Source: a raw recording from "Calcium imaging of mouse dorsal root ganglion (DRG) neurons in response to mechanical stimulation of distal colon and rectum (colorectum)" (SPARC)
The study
The authors record dorsal root ganglion (DRG) neurons in ganglia still connected to the mouse colorectum, to characterize how colorectal afferents respond to chemical stimuli (acidic hypertonic solution, inflammatory soup) and in which ganglia they lie. Mechanical stimuli (distension, mucosal shear) came first.

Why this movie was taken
It is one of many recordings across T12 to S1 ganglia. It shows the L5 ganglion of a 25.8-week male, zymosan group (not explained in the record), ex vivo, widefield. VGLUT2 sensory neurons express the calcium sensor GCaMP6f (brighter when calcium rises). Judging by the file name, the stimulus is probably graded colorectal distension, 15 to 60 mmHg; onset times are not recorded. Top: fluorescence, reduced in size. Bottom: the same field, aligned, showing each spot's rise over baseline relative to its surroundings (black none, white 4%), lightly smoothed in space and time. It hides field-wide changes; movement, focus shifts or debris can light it up, and rings or crescents during shifts are probably dust. 175 frames are listed as 0 to 34.8 s, one in 12 kept, so brief events can be missed. Scale not recorded; the record's pixel size and frame rate do not fit this file. Few neurons in a ganglion serve the colon, and the recording may be uneventful.

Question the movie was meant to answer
Do any neurons in this ganglion change their calcium signal during the stimulus, and if so where and when?

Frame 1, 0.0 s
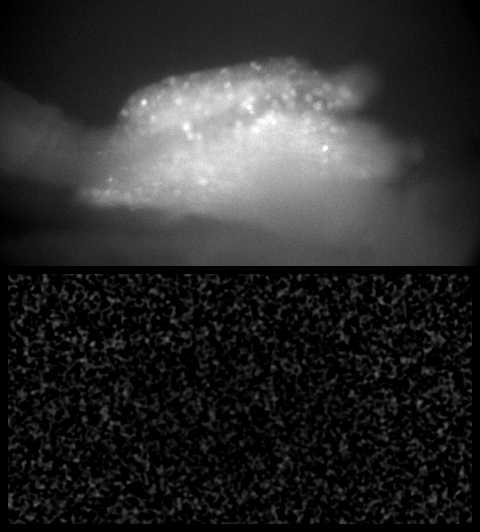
The L5 dorsal root ganglion houses the cell bodies of sensory neurons, each sending one axon branch to peripheral tissue and another into the spinal cord. Here the round somata of VGLUT2 neurons, most of them glutamatergic afferents, stand out by their GCaMP6f, crowded along the ganglion's upper margin and scattered through its centre; the hazy glow between them probably comes from deeper cells and axons, and the paler bands tapering away at either end are probably nerve or root.

In a colonic afferent, stretch of the gut wall opens mechanically gated channels at the ending, and spikes travel toward the cord. Those that invade the soma open voltage-gated calcium channels, so GCaMP6f should brighten within a fraction of a second and fade over a second or so, longer if firing persists. Graded distension, the probable stimulus, would test which cells respond and at what pressure. In other work, most L5 afferents serve the hindlimb and few serve the colon, so few or no responders would be unsurprising.

For now the ganglion looks quiet: the rise map holds only fine noise, equally outside the tissue, with no soma-sized spot. The few brightest somata therefore probably reflect high sensor expression or resting calcium, which one frame cannot separate, rather than current firing.

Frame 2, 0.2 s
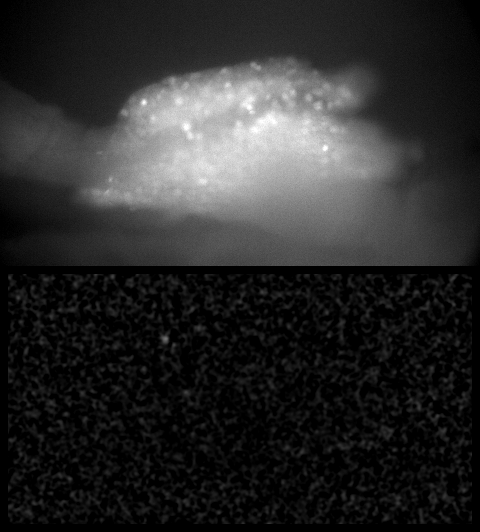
No neuron can yet be said to raise its calcium, although one spot at the ganglion's upper margin, toward its left end, now stands above the noise in the rise map at about a third of its 4% range. A few spikes invading a cell body and opening its voltage-gated calcium channels could produce so small a rise. But its start cannot be dated: the fluorescence there is already high at 0.0 s, when the rise map is too noisy to show it. The spot also sits on the steep rim of the tissue, just outside the nearest visible soma, where a displacement of a small fraction of a cell diameter could mimic a response.

The rest of the ganglion stays quiet. A much fainter speck near one of the bright central somata barely exceeds the background and is not yet evidence of firing. With stimulus onset unknown, even a true rise this early could be spontaneous activity rather than a response to distension.

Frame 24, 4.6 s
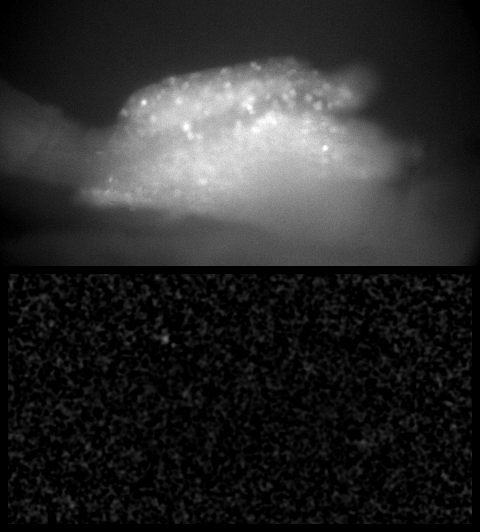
The one candidate at the upper margin keeps its small signal for more than 4 s, fluctuating but neither building nor fading away. My earlier suggestion of a few spikes now looks unlikely, because GCaMP6f should have dimmed within a second or two of so brief a burst. Steady low-rate firing could hold calcium up this way, but the signal lies on the tissue rim and matches no brightening soma, so a slight, steady displacement of that edge explains it at least as well.

A faint, elongated haze along the ganglion's lower right flank is clear by 0.8 s, strongest near 1.8 s, and then persists at varying strength to 4.6 s. It is far broader than a cell body and follows the tissue border, so it probably reflects slight movement or focus change rather than neuronal calcium. No other soma rises convincingly, so no neuron yet shows a clear distension-like response.

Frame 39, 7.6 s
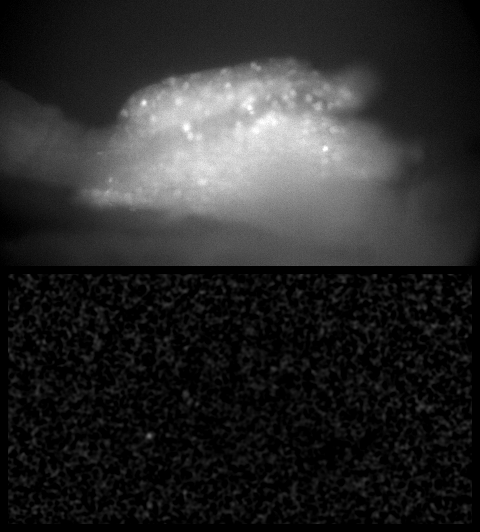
A neuron in the ganglion's lower left interior probably fires a brief burst. A compact, soma-sized spot brightens between 7.0 and 7.4 s, by about 2% over its surroundings, and is falling by 7.6 s, after a weaker rise at the same place from about 5.4 to 5.8 s. Spikes letting calcium into the soma, followed by clearance, would produce two such transients. The cell lies away from the tissue edge, and the second rise comes after the ganglion has settled from a small shift, so movement alone explains it poorly. No distinct soma is visible there at rest, so the cell is probably deep or dimly labelled.

The first candidate, at the upper margin, falls from 5.6 s and is lost by 6.8 s, just as the whole ganglion shifts by a small fraction of a cell diameter between 6.4 and 7.0 s. The haze on the lower right flank goes over much the same time. Edge displacement is therefore a better explanation for both than firing that stops. No group of neurons rises together as strong distension might produce.

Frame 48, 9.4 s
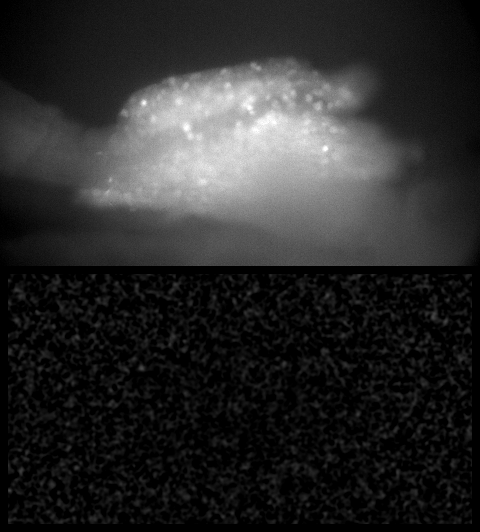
The lower left interior neuron's calcium signal decays and the ganglion returns to quiet. Its spot weakens at 7.8 and 8.0 s and is lost in the noise soon after, so the whole transient lasts about a second, with a rise faster than its fall. That course suits a few spikes followed by calcium extrusion and GCaMP6f dimming, and a flicker or drifting debris would be less likely to fade in place. No soma is distinct there at rest, so the identification as a neuron remains probable rather than certain. One brief burst does not make it a distension responder. Equally, its brevity does not exclude one, because in this kind of preparation colorectal afferents can give only a few spikes to a threshold stimulus lasting seconds (PMC6513768).

A small spot at the upper margin at 8.0 to 8.2 s lies about a cell diameter along the rim from the first candidate and does not last. A very faint speck toward the upper right, at 9.2 and 9.4 s, does not clear the noise. Either distension has not begun, or it is not driving a lasting rise in the cells in focus; this interval cannot tell which.

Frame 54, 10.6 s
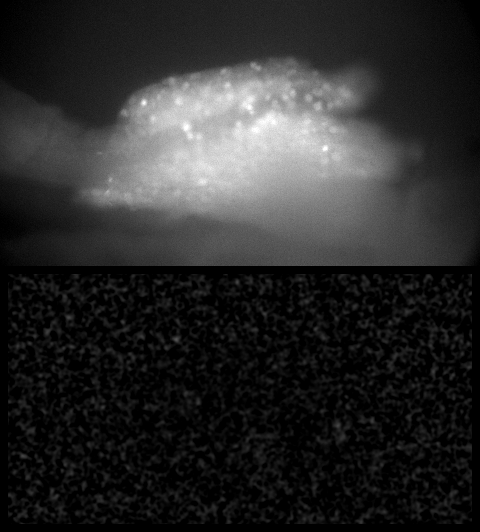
The ganglion stays quiet, with no neuron building or holding a calcium rise. A faint speck beside the bright soma near the left end of the upper margin is strongest at about 9.6 s, weakens by 9.8 s and is lost by 10.0 s. It could be a very small burst of firing, but it lies on that bright cell's flank, where a slight shift could produce it too. The speck toward the upper right does not persist either, so it was probably noise.

At 10.6 s a weak, diffuse patch appears beside the bright somata on the right flank, together with a small spot on the upper rim. Neither matches a brightening soma, and the ganglion begins to shift slightly at this moment, so movement is a likelier cause than spikes in two distant places at once.

If distension is already under way, it is not recruiting the neurons in focus to a detectable level; a stimulus yet to begin would look the same.

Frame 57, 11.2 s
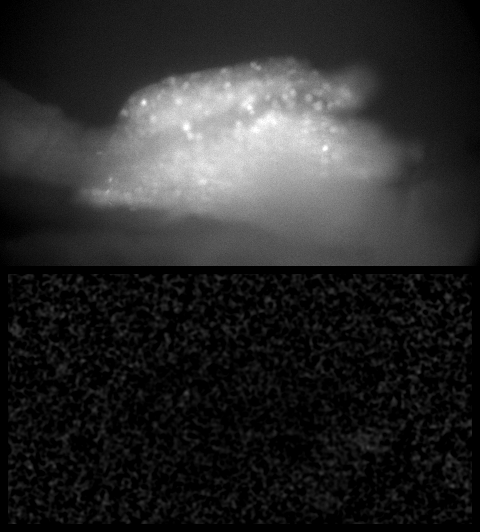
The ganglion's neurons still show no convincing calcium rise. The weak patch beside the bright somata on the right flank has faded into the noise by about 10.8 to 11.0 s without strengthening in place, so it gives no support for spikes in those cells.

At 11.2 s a faint, broad haze gathers instead along the lower right border, where the tissue blurs out of focus. It spans several cell widths, has no round core, and lies in about the same region as the haze of the first seconds. GCaMP6f confined to one soma should give a compact spot, so a small recurring shift or focus change of this edge is the likelier cause. Such movement might be transmitted from the attached colon, but that is a guess. Summed calcium in deep, out-of-focus cells or axons cannot be excluded.

A speck at the brightest central soma barely exceeds the noise, and that cell does not visibly brighten.

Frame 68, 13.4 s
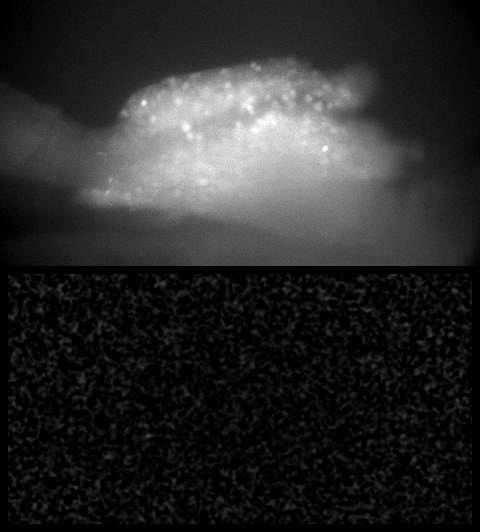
Most neurons remain quiet, with no soma building or holding a calcium rise through 13.4 s. The haze on the lower right border lingers, patchy and uneven, to 12.0 s and is gone by 12.4 s, just as the ganglion shifts back toward its earlier position. It never condenses into a cell-sized core, so movement of the out-of-focus edge fits better than firing, though summed calcium in deep cells remains possible.

A faint speck at the upper margin, toward its left end, appears from about 11.8 to 12.4 s and then sinks into the noise. It lies where the first candidate was, on the tissue rim, and its loss with the same shift again points to edge movement.

In the lower left interior, a small, slightly elongated speck at 13.4 s falls exactly where the candidate neuron fired at 7.4 s. The same cell may be starting another weak burst, but the rise is small and has yet to persist. Steady firing by a stretch-sensitive afferent in focus should have outlasted these flickers, so none is evident here.

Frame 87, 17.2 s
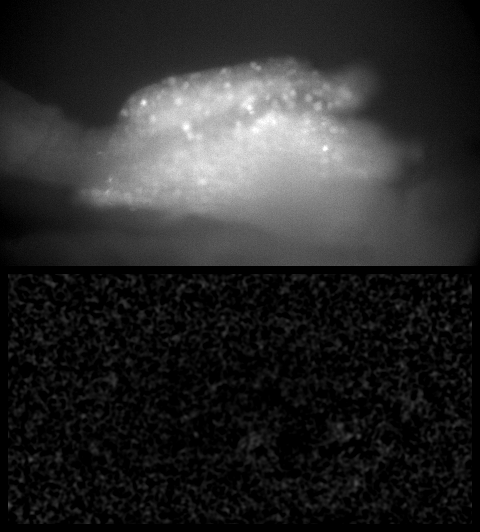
The candidate neuron in the lower left interior fires again. Its soma-sized spot glows weakly near 13.6 and 14.4 s, then brightens clearly at 15.6 to 16.0 s by about 2% over its surroundings and fades by about 16.6 s. Movement is a poor explanation, because the ganglion hardly shifts at that time and the spot returns to exactly the same place. Each transient is what a short burst of spikes, letting calcium into one deep or dimly labelled soma, would give. The signal does not build from one burst to the next, so nothing ties it to a rising distension pressure. A spot on the upper rim at 15.6 to 15.8 s and again near 16.8 s lies about a cell diameter from the first candidate and matches no soma.

At 17.2 s faint haze appears in patches below the central somata and beneath the bright soma on the right flank, with darker gaps between them. The ganglion starts to shift again here, so the blurred lower tissue is probably moving or changing focus. Summed calcium in deep somata or axons could also give a broad glow, but would be more plausible if the haze grew in place. The haze cannot be used to date the distension.

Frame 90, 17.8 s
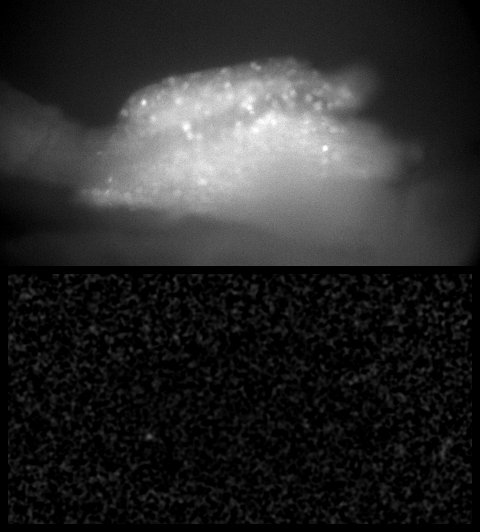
The candidate neuron in the ganglion's lower left interior probably raises its calcium again. Its compact, soma-sized spot is absent at 17.2 s and clear at 17.6 and 17.8 s, at the same place as at 7.4 and 15.8 s. Repeated short bursts in one deep cell would do this, each letting calcium in through voltage-gated channels, and the exact recurrence makes random noise unlikely. The ganglion does shift slightly around 17.4 s, which weakens this one event, but the earlier rise at 15.8 s came without such a shift. A spot on the upper rim, beside the first candidate's position, is fainter and matches no soma.

The haze in the lower tissue holds through 17.4 s, then is almost gone at 17.6 s. If the listed times are right, summed calcium in many deep cells would probably not clear so abruptly, so a shift or focus change is likelier. No group of neurons responds together.

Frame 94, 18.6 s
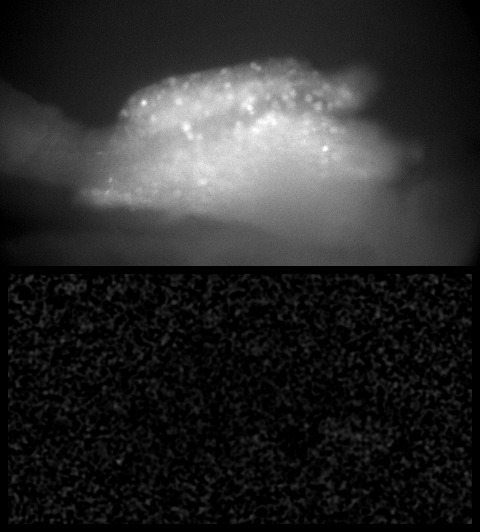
The candidate neuron in the lower left interior clears its calcium again: the spot of 17.8 s is weak at 18.0 s, lost in the noise by 18.2 s, and does not return by 18.6 s. A fall over a few tenths of a second is quick but within what GCaMP6f can show after a few spikes, so the loss does not count against firing. It does show that the cell is not firing steadily, as a slowly adapting stretch-sensitive afferent might under maintained distension.

A different faint speck, at the ganglion's lower left tip near its border, is visible at 18.4 and 18.6 s. It is still weak, so it is not yet good evidence of spikes.

Weak haze gathers again beneath the bright soma on the right flank at 18.6 s, beside a darker patch and without a cell-sized core, as the whole ganglion shifts by a small fraction of a cell diameter. The timing again suggests slight tissue movement more than neuronal calcium. No neuron in focus shows a lasting response.

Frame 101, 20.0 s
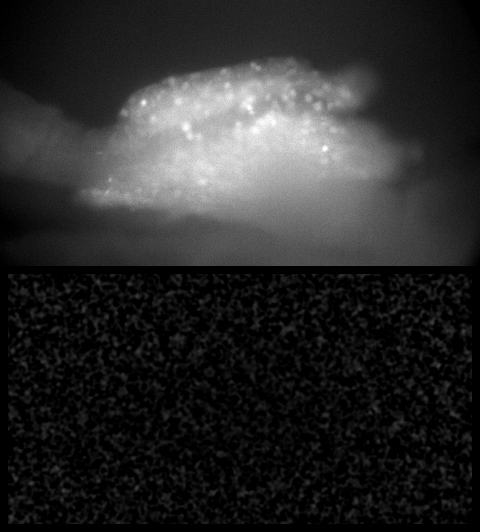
A cell at the lower left tip may give one calcium transient. Its compact speck, visible from about 18.4 s, peaks near 19.0 s at roughly 2% over its surroundings and is gone by 19.4 to 19.6 s. A short burst of spikes followed by calcium clearance could last this long. The speck began before the ganglion shifted at 18.6 s, and it fades while the ganglion stays displaced, so a shift that reverses does not explain it well. Still, it is small, lies near the tissue border and is seen once, with no distinct soma at its centre.

The signal at the first candidate's position on the upper rim also rises from 18.6 to 19.2 s and disappears by about 19.6 s. It appears with the shift itself and lies on the steep edge of the tissue, so movement is the better explanation there.

The right-flank haze also weakens by 19.0 s. From 19.6 to 20.0 s the ganglion is quiet, and no neuron in focus shows the prolonged rise that sustained firing during distension should produce.

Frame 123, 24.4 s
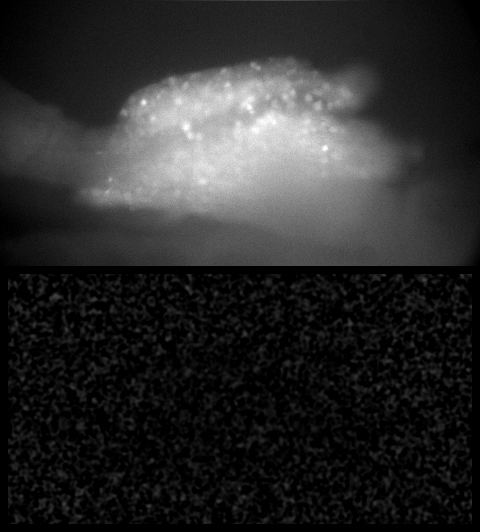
The ganglion's visible neurons stay quiet from 20.0 to 24.4 s: no soma builds or holds a calcium rise, and the bright cells at the upper margin, centre and right flank keep their fluorescence. Neither the lower left interior candidate nor the lower left tip gives another clear transient.

Only the upper rim changes. A spot about a cell diameter from the first candidate's position glows weakly around 20.4 and 21.6 s and more clearly from 23.4 to 24.0 s. The last of these accompanies a slight shift of the whole ganglion, and the spot lies on the tissue edge with no soma brightening, so it is probably displacement rather than spikes. The right-flank haze stays away for most of the interval.

A slowly adapting colonic afferent in focus, firing steadily under distension, should have kept its GCaMP6f raised for much of this interval. Either the colon is not being stretched now, or no visible cell responds detectably; short bursts could still be missed.

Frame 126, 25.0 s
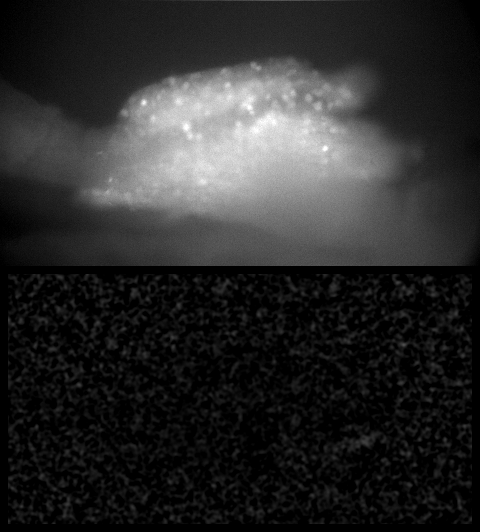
The neurons in focus remain quiet, and what returns at the end of this interval looks like tissue movement rather than calcium entry. After several seconds without it, weak haze reappears along the ganglion's lower right border, barely above the noise at 24.8 s and clearer at 25.0 s. It is elongated along the out-of-focus edge below and beyond the bright soma on the right flank, spans more than one cell width, and has no round core. That soma does not visibly brighten.

This is again roughly the region where the earlier haze came and went, so the same edge is probably shifting or changing focus slightly. Summed calcium in deep cells or axons, perhaps recruited by colonic stretch, would remain possible if the haze grew and held in place. A speck near the lower left tip at 24.6 s does not persist, so it gives no evidence of spikes.

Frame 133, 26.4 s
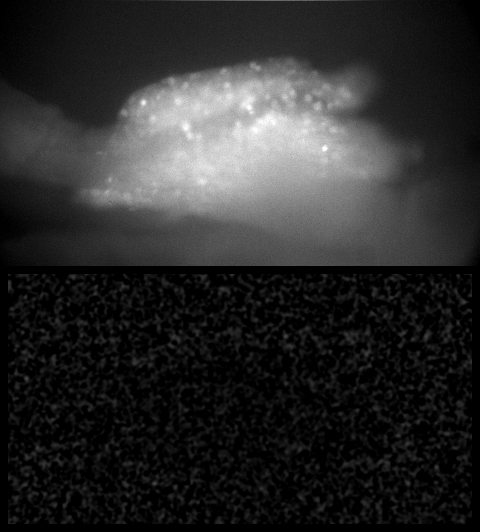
The ganglion's neurons stay quiet through 26.4 s, and the latest haze on the lower right border gives no support for recruitment of deep afferents. It holds to 25.2 s, thins by 25.4 s and is mostly lost in the noise by 25.6 s, never growing or forming a cell-sized core. At 25.2 s the whole ganglion jumps sideways by a small fraction of a cell diameter and stays displaced. Calcium clearance after a short burst could take about as long as the haze took to fade, so timing alone does not exclude deep cells or axons. But the haze keeps its elongated shape along the blurred edge, the bright soma beside it does not change, and the jump comes at the same moment, so movement is likelier.

A few weak specks among the somata toward the upper right at 25.6 s are gone by 26.0 s and barely exceed the noise, so they are not evidence of spikes. No cell in focus shows the lasting GCaMP6f rise expected of a stretch-sensitive afferent firing steadily.

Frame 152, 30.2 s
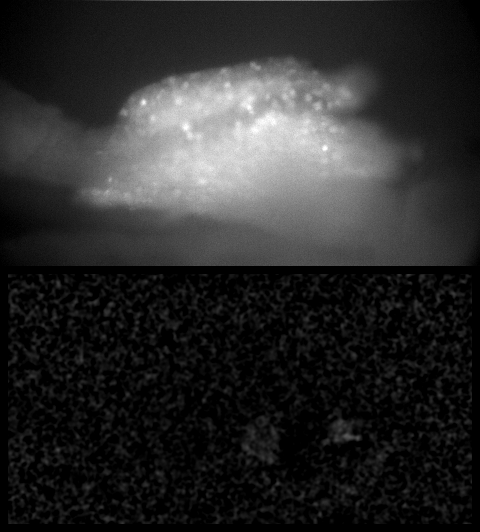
No soma in focus shows a convincing calcium rise; the two clearest changes look like movement. A spot on the upper rim holds from about 26.8 to 28.8 s, strongest at 28.0 to 28.2 s, dims at 29.0 s and returns more weakly from 29.2 to 29.8 s. Two seconds of glow could mean sustained firing, as a stretch-sensitive afferent would give. But this is not the first candidate: it lies about a cell diameter further along the margin, and it tends to glow when that place is dark. Such alternation on either side of a notch in the tissue edge is expected from displacement, and the ganglion has sat shifted sideways since 25.2 s.

At 30.2 s, after nothing there at 29.6 s, two patches several cell widths across appear together, one below the central somata and one beneath and beyond the bright soma on the right flank, with a darker gap between them. This repeats the pattern at 17.2 s, the bright soma does not change, and the ganglion shifts back at about 30.0 s. The deeper tissue is therefore probably moving or changing focus, perhaps with dust contributing; summed calcium in deep cells is less likely.

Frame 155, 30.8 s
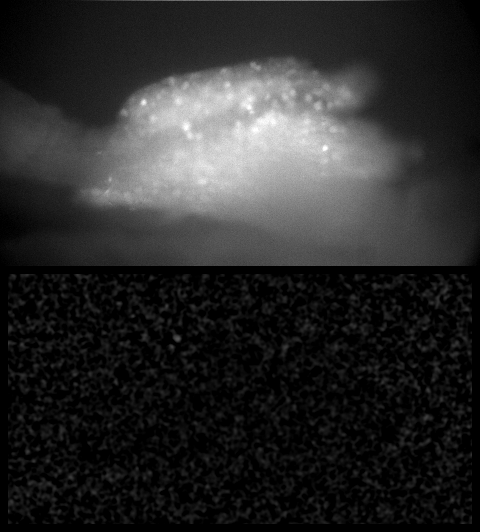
The brightening on the upper margin is again at the rim, not in a recognisable neuron. The spot that glowed at 28 s, about a cell diameter from the first candidate, is at most faint at 30.4 s, clear at 30.6 s and slightly weaker at 30.8 s, while the first candidate's own position stays dark. A few spikes could raise GCaMP6f this fast. But no soma there visibly brightens, and the ganglion has just shifted back from its sideways displacement, which would change the brightness of a steep edge.

The spot also emerges as the two patches in the lower tissue, still present at 30.4 s, drop almost into the noise by 30.6 s. Summed calcium in many deep cells would probably clear more gradually, so this abrupt loss favours a shift or focus change. The lower left interior neuron gives no new transient, and no cell shows sustained firing during distension.

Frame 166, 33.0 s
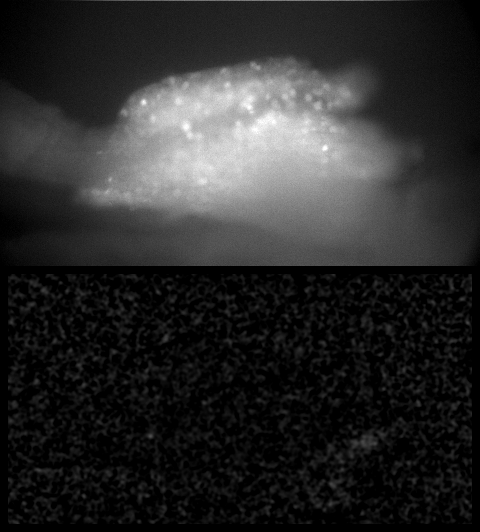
The upper-rim spot does not sustain its signal: it weakens after 30.8 s and is lost by about 31.4 s. A few spikes followed by calcium clearance could last this long, but no soma brightened there and the spot followed a shift of the ganglion, so it does not count as a response to distension. The neurons in focus are then quiet through 32.2 s.

The candidate neuron in the lower left interior begins to brighten again at 32.8 to 33.0 s. The rise is still weak, about 1%, but it is at exactly the place of the transients at 7.4, 15.8 and 17.8 s, so another short burst in the same cell is plausible.

Haze returns on the lower right border at 32.6 s and is stronger and longer at 33.0 s, running obliquely along the blurred edge below and beyond the bright soma on the right flank. It does grow over these 0.4 s, as summed calcium in deep cells or axons might, but it has no soma-sized core and the bright soma is unchanged. The recurring place and shape still make a slight shift or focus change likelier.

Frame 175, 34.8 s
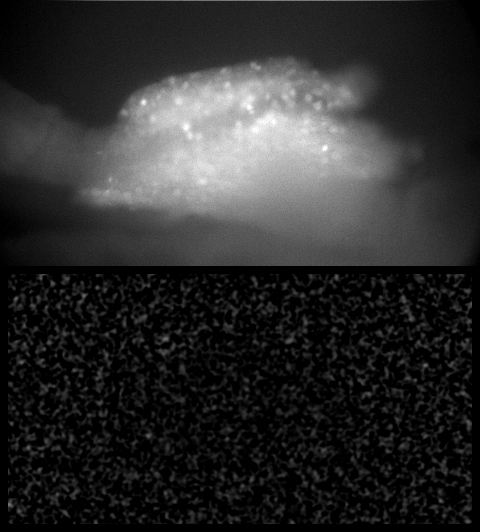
The lower left interior neuron probably gives one more burst before the recording ends: its spot holds from 33.0 to 33.6 s, is lost by 34.0 s, and may be starting again at 34.8 s. The haze drops out while this spot persists, so the two are not the same movement. Other recordings of this ganglion, including ones under mucosal shear, show small transients at the same place, so the cell is probably active on its own rather than driven by distension.

The haze on the lower right border holds at 33.2 s, is lost by 33.6 s, returns in nearly the same place at 34.0 and 34.2 s, and is gone by 34.4 s. Such quick switching along a blurred edge, beside an unchanged bright soma, fits repeated small shifts better than calcium. The first candidate's position on the upper margin brightens clearly from 34.4 to 34.8 s, close to its early strength, but it is still the tissue rim and matches no soma.

If distension was applied, it recruited no detectable sustained firing in the visible somata. Deep cells, brief bursts and an unrecorded stimulus onset keep this from proving that L5 lacks colonic afferents.

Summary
The L5 ganglion holds the somata of sensory neurons. In colonic afferents, stretch-evoked spikes that invade the soma should let calcium in through voltage-gated channels and brighten GCaMP6f within a fraction of a second, for longer if firing persists. Here the brightest somata kept nearly constant fluorescence from 0 to 34.8 s, and none built a sustained rise. One soma-sized place in the lower left interior gave brief transients of about 1 to 2%: near 5.6, 7.4, 15.8, 17.8 and 33.4 s. It was largely independent of tissue movement. A speck at the lower left tip rose once, at 18.4 to 19.2 s. Two spots about a cell diameter apart on the upper rim alternated, one bright from 0 to about 6.6 s, at 12 s and at the end, the other at intervals from 8 to 31 s and most clearly at 26.8 to 28.8 s. Broad haze came and went over the lower right tissue, at about 0.8 to 5.4, 11.2 to 12.0, 17.2 to 17.4, 18.6, 24.8 to 25.2, 30.2 to 30.4 and 32.6 to 34.2 s. The whole ganglion shifted by small fractions of a cell diameter, notably near 6.6, 10.6, 12.4, 17.4, 18.6, 25.2 and 30.0 s, and this probably explains the rim spots and most of the haze.

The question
One neuron probably changed its calcium: the lower left interior cell, in short bursts. Nothing ties it to distension, and transients at the same place in other recordings of this ganglion, including ones under mucosal shear, suggest spontaneous activity. The lower left tip is a weaker, single candidate, and the upper-rim spots are probably movement. No visible soma showed a sustained response; a rise of about 5% in one would almost certainly have been detected, whereas rises of 2% or less would mostly be missed. Finding no clear responder fits earlier work in this kind of preparation, in which only 7 of 791 colorectal afferents lay in L5, all of them high-threshold (PMC6513768). The frames at 9.0 and 20.0 s show the quiet state, and those at 7.4 and 15.8 s the interior cell. Because stimulus onset is unrecorded and brief bursts can be missed, the result does not show that L5 lacks colonic afferents.

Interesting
1. The lower left interior cell kept returning to the same place in brief bursts. It is probably a deep or dimly labelled neuron firing spontaneously, perhaps more readily after zymosan, which is a guess. I am fairly confident that the signal is local and real, less so that it is unrelated to the gut. Full-rate traces with recorded pressure, retrograde tracing from the colon, and lidocaine on the spinal nerve would test it; lidocaine silenced most spontaneous transients in inflamed L4 ganglia (PMC11017743).

2. The upper-rim spots and the lower right haze changed with small shifts of the ganglion. I am fairly confident of movement or focus change, but its origin is unknown: filling of the colon, bath flow and stage drift are all possible. Gut contractions are less so if the bath held nifedipine, as in the published preparation (PMC6513768). Imaging a calcium-insensitive label alongside colonic pressure, with bath flow on and off, would test this.

3. Somata differ greatly in steady brightness. They may differ in sensor expression, resting calcium or depth. The stability is clear but the cause unknown. Normalizing to a co-expressed red protein, or to saturated GCaMP6f after ionomycin, would separate these, and retrograde tracing from the colon would show whether brightness relates to target.

